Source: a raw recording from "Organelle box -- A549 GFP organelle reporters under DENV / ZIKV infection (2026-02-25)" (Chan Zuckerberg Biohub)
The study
Live A549 human lung adenocarcinoma cells, each well carrying one GFP-tagged organelle marker, were imaged in 3D every 6 h on a spinning-disk confocal in two uninfected wells, a dengue-virus well and a Zika-virus well. With this marker there are 9 dengue, 9 Zika and 17 uninfected fields; fields of one well may overlap and are not independent replicates.

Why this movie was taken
It is one field of the dengue well (C4), part of a collection for comparing organelle markers and cell appearance across conditions; it was not chosen for what it shows. Left panel: GFP-tagged ATP1B3, a plasma membrane marker, as a maximum projection that may not span the full cell depth, shown with gamma 0.7 and fixed contrast; the brightest parts can saturate. Right panel: label-free phase of the same field, one plane. 0.352 µm per pixel. Four frames, at 0, 6, 12 and 18 h after the first; filming began a few hours after virus was added, exact delay and dose not given. No channel reports which cells are infected. Cells can move, divide or detach unseen between frames. Bleaching, drift and focus are uncorrected.

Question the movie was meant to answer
Does the distribution or brightness of ATP1B3-GFP, or the shape, number or position of the cells, change over 18 h in the dengue-virus well, and does any change differ from the uninfected and Zika wells?

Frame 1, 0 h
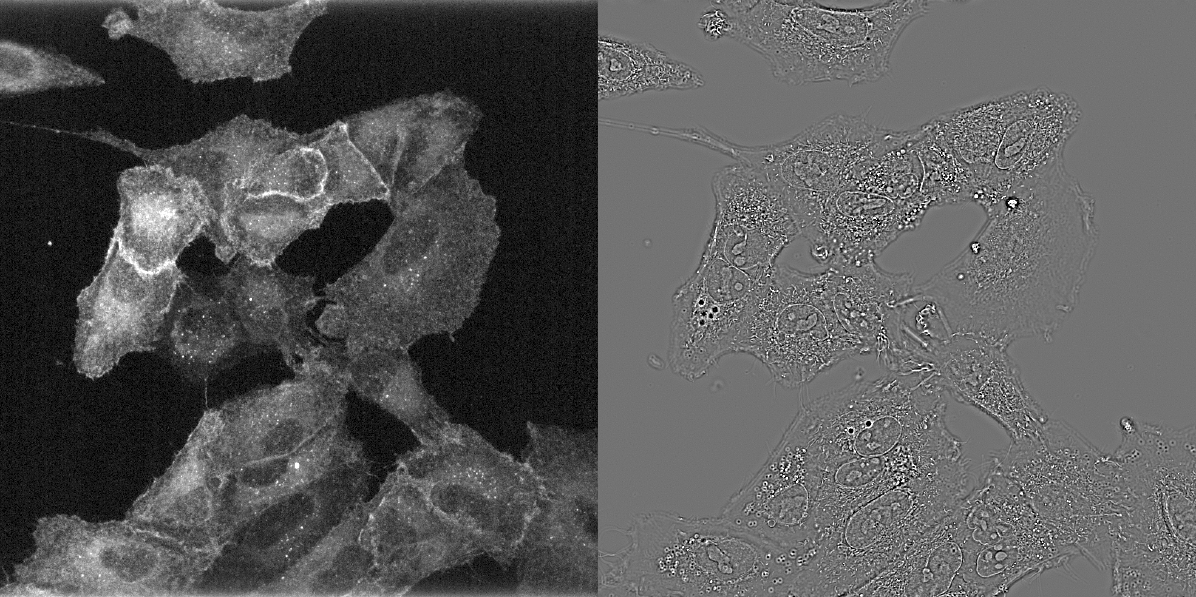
These A549 lung cancer cells are using the Na⁺/K⁺-ATPase to export sodium and import potassium, keeping up the gradients that set cell volume and membrane potential. ATP1B3 is the pump's β3 subunit. From other work, β subunits fold with the catalytic α subunit in the ER and escort it through the Golgi to the surface, and endocytosis brings pumps back in. Dengue enters by endocytosis, copies its RNA on remodelled ER and sends virions out through the secretory pathway, so infection could plausibly alter pump delivery, cell adhesion or shape over 18 h.

For now the cells look healthy. They form a loose, well-spread island with gaps, thin ruffled edges and one long, thin process reaching out across bare substrate, and phase shows intact nuclei with nucleoli and granular cytoplasm. ATP1B3-GFP covers cell surfaces and is strongest along some cell–cell contacts, where two membranes stand edge-on and their signals add; local enrichment is also possible. Scattered puncta are probably endosomes or other transport vesicles. Neighbours differ severalfold in brightness, most likely from unequal expression or cell thickness. Vacuoles or droplets in a few cells are not specific to infection. Nothing here identifies infected cells, and a few hours after virus addition little visible damage would be expected.

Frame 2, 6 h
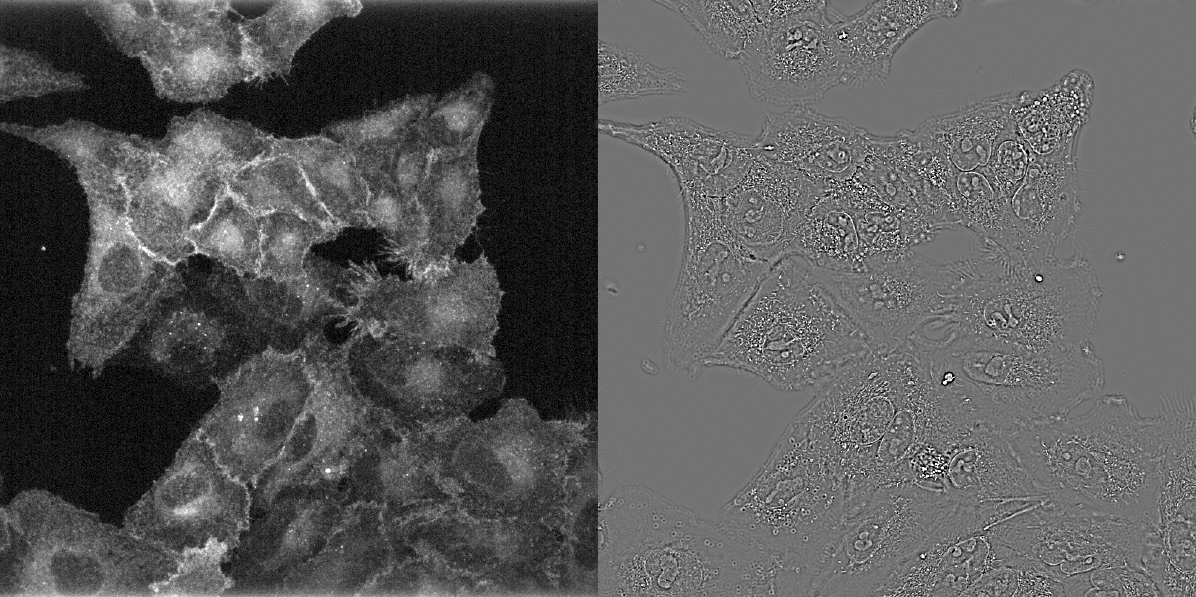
The cells are still migrating and have packed closer together, with no clear sign of viral damage. The upper group has traded its few isolated contacts for a nearly continuous network of ATP1B3-rich borders, and the central gaps have narrowed. New contacts probably bring neighbouring membranes edge-on, and the pump may also be held there: in other epithelia, β1 subunits bridge adjacent cells, but this is less established for β3.

More nuclei now lie in the field, including where one broad, flat cell had spread on the right side of the island. Division, immigration or both could explain this; no mitosis was caught. Across the remaining gap there, cells face each other with finger-like membrane projections, either filopodia reaching out or retraction fibres left as edges withdrew.

A dim cell keeps its low surface signal and scattered puncta, consistent with stable cell-to-cell differences in expression. Nuclei and nucleoli look intact, and no wave of rounding or detachment is visible. Ordinary growth and crowding could explain all of this, so it cannot be assigned to dengue.

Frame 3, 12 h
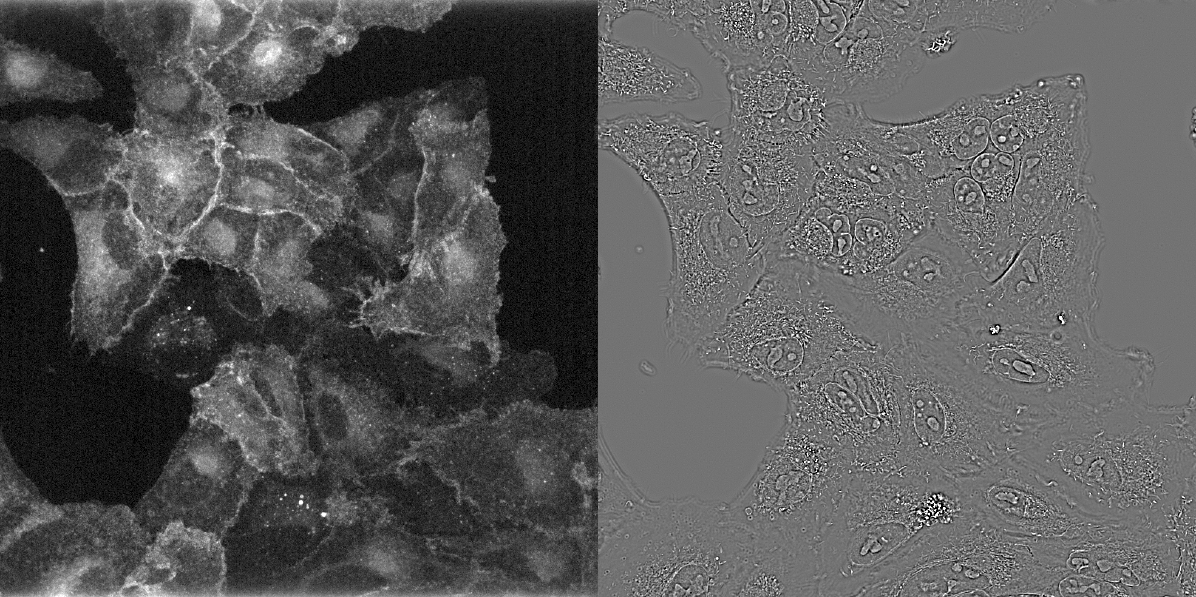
The separate colony above has joined the island, and the cells are knitting into one sheet. Its cells have crossed the channel between the two groups, and an ATP1B3-rich border now runs through the junction. A few thin membrane bridges span the last opening. The crossing fits ordinary migration into free space, with adhesion following on contact; phase cannot show the adhesion molecules.

The central gap, roughly 200 µm² of bare substrate at 6 h, has also closed. A low-expressing cell that lay along its edge has apparently spread into it, and its nucleus is now visible where ATP1B3 is faint. The neighbouring cell's fingers still face this dim cell, so they now probably touch or overlie it.

Averaged over the cell-covered area, ATP1B3 has dimmed by about a sixth since 6 h, while strong borders persist in the upper group. Spreading into thinner cells, entry of dim cells, bleaching or reduced pump supply could all contribute. The persistently dim cell has lost diffuse signal too but keeps puncta beside its nucleus, probably endosomes or lysosomes. Lower in the island, another dim cell carries a compact cluster of refractile droplets.

A small granular clump at the upper colony's edge may be a dead cell or debris, but nuclei elsewhere look intact. The joining and closure look like normal crowding, and nothing here identifies infected cells.

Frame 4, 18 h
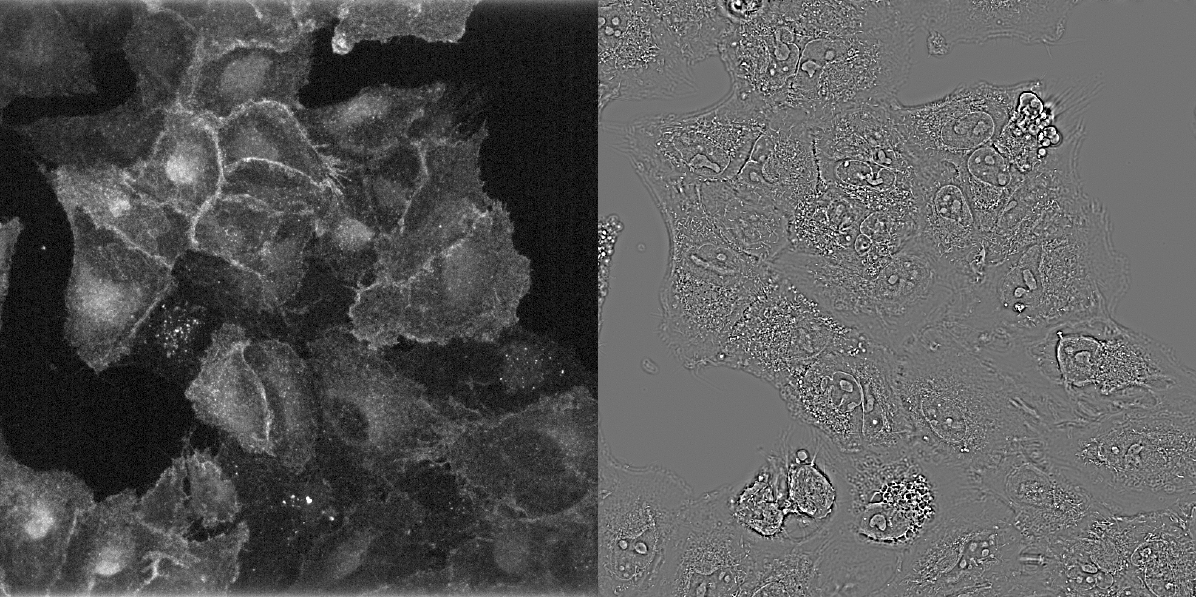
Surface ATP1B3 has dimmed across much of the sheet, and at least one cell has apparently died. Averaged over cell-covered area, the signal is about 15% lower than at 12 h and 30% below the start, and the brightest membranes have weakened too. Borders persist and rearrange, so pumps have not left the contacts altogether. Three uninfected fields, imaged on the same schedule, lost only about 1–19% over 18 h, so bleaching alone is an unlikely explanation. Dengue represses host translation in A549 and other human cells (PMC5225315), which could slow pump replacement, but thinner cells, focus and differences between wells remain possible.

At the island's upper right corner a cell has broken into a cluster of refractile blebs, as in apoptosis. ATP1B3 is faint there, and fine retraction fibres remain where the edge drew back. Lower down, two compact cells of similar size face each other across a narrow cleft, within the area a single-nucleated cell covered at 12 h. They are most likely daughters respreading after an unseen division, though shrinking neighbours are not excluded. The droplet-bearing cell beside them has become compact, with droplets packed around its nucleus. Another cell on the right has thickened around its nucleus, but the dim membrane around it stays spread.

The persistently dim cell keeps about as many ATP1B3 puncta as before; they are slightly brighter. Cell compaction and debris also occur in uninfected fields, so none of these shape changes can be assigned to dengue.

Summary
The Na⁺/K⁺-ATPase exports sodium and imports potassium, maintaining cell volume and membrane potential. From other work, its β subunit escorts the α subunit to the surface, and endocytosis retrieves pumps. ATP1B3-GFP mostly reports where and how much of this tagged subunit is present, not pump activity.

At 0 h the A549 cells formed a loose island with a few bright contacts. By 6 h they had packed closer, built a network of ATP1B3-rich borders and put more nuclei in the field, through division, immigration or both. By 12 h the upper colony had joined the island, a low-expressing cell had filled the central gap, and average ATP1B3 signal had begun to fall. Migration and new contacts explain most of the rearrangement.

At 18 h ATP1B3 was dimmer still, and one corner cell had apparently broken into refractile blebs. Two compact neighbours are most likely respreading daughters; a droplet-bearing cell had become compact and a right-hand cell had thickened around its nucleus. Most cells stayed spread, and borders were rearranged and weaker but not lost.

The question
This movie answers the question partly. Cell shape, position and local density clearly changed: compare 0 and 6 h for packing, 6 and 12 h for colony joining, and 12 and 18 h for compaction and blebbing. Brightness changed too. Averaged over cell-covered area, ATP1B3 was nearly unchanged at 6 h, down about 17% at 12 h and about 30% at 18 h. A second dengue-well field lost about 42–44% and one Zika field about 54%, while three uninfected fields, from two wells, lost about 1–19%. The stronger loss in the virus wells therefore looks real beyond shared bleaching, but few fields, one well per virus, cell thickness and focus limit it. Packing and border building occur in uninfected fields as well, and so do cell compaction and debris, so those are not dengue-specific. Infected cells are unmarked, so neither the dimming, the damage nor the survival can be assigned to infection cell by cell.

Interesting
1. ATP1B3 dims more in the virus-well fields examined than in the uninfected ones. Dengue and Zika repress host translation (PMC5225315), so reduced replacement of pumps is one guess; increased endocytosis, degradation or thinner cells are others. I am fairly confident of the difference between these fields, unsure of its cause. Viral antigen staining with surface and total ATP1B3, across all fields, would test it.

2. In the droplet-bearing cell, bright ATP1B3 puncta lie close to the refractile cluster at 12 and 18 h, and the cluster precedes the compaction. The puncta may be lysosomes storing pump, or autofluorescent material. I am fairly sure of the proximity, unsure of the identity. LAMP1 and lipid stains, plus untagged cells, would test this.

3. Dim cells combine weak surface signal with conspicuous puncta; one has had them since 0 h, and its diffuse signal fell while its puncta stayed about as numerous. Low expression could unmask ordinary endosomes, or these cells may retain internalised pump as the surface pool declines. I am moderately confident in the pattern. Surface-labelled pulse–chase, with viral antigen staining afterward, would separate these.

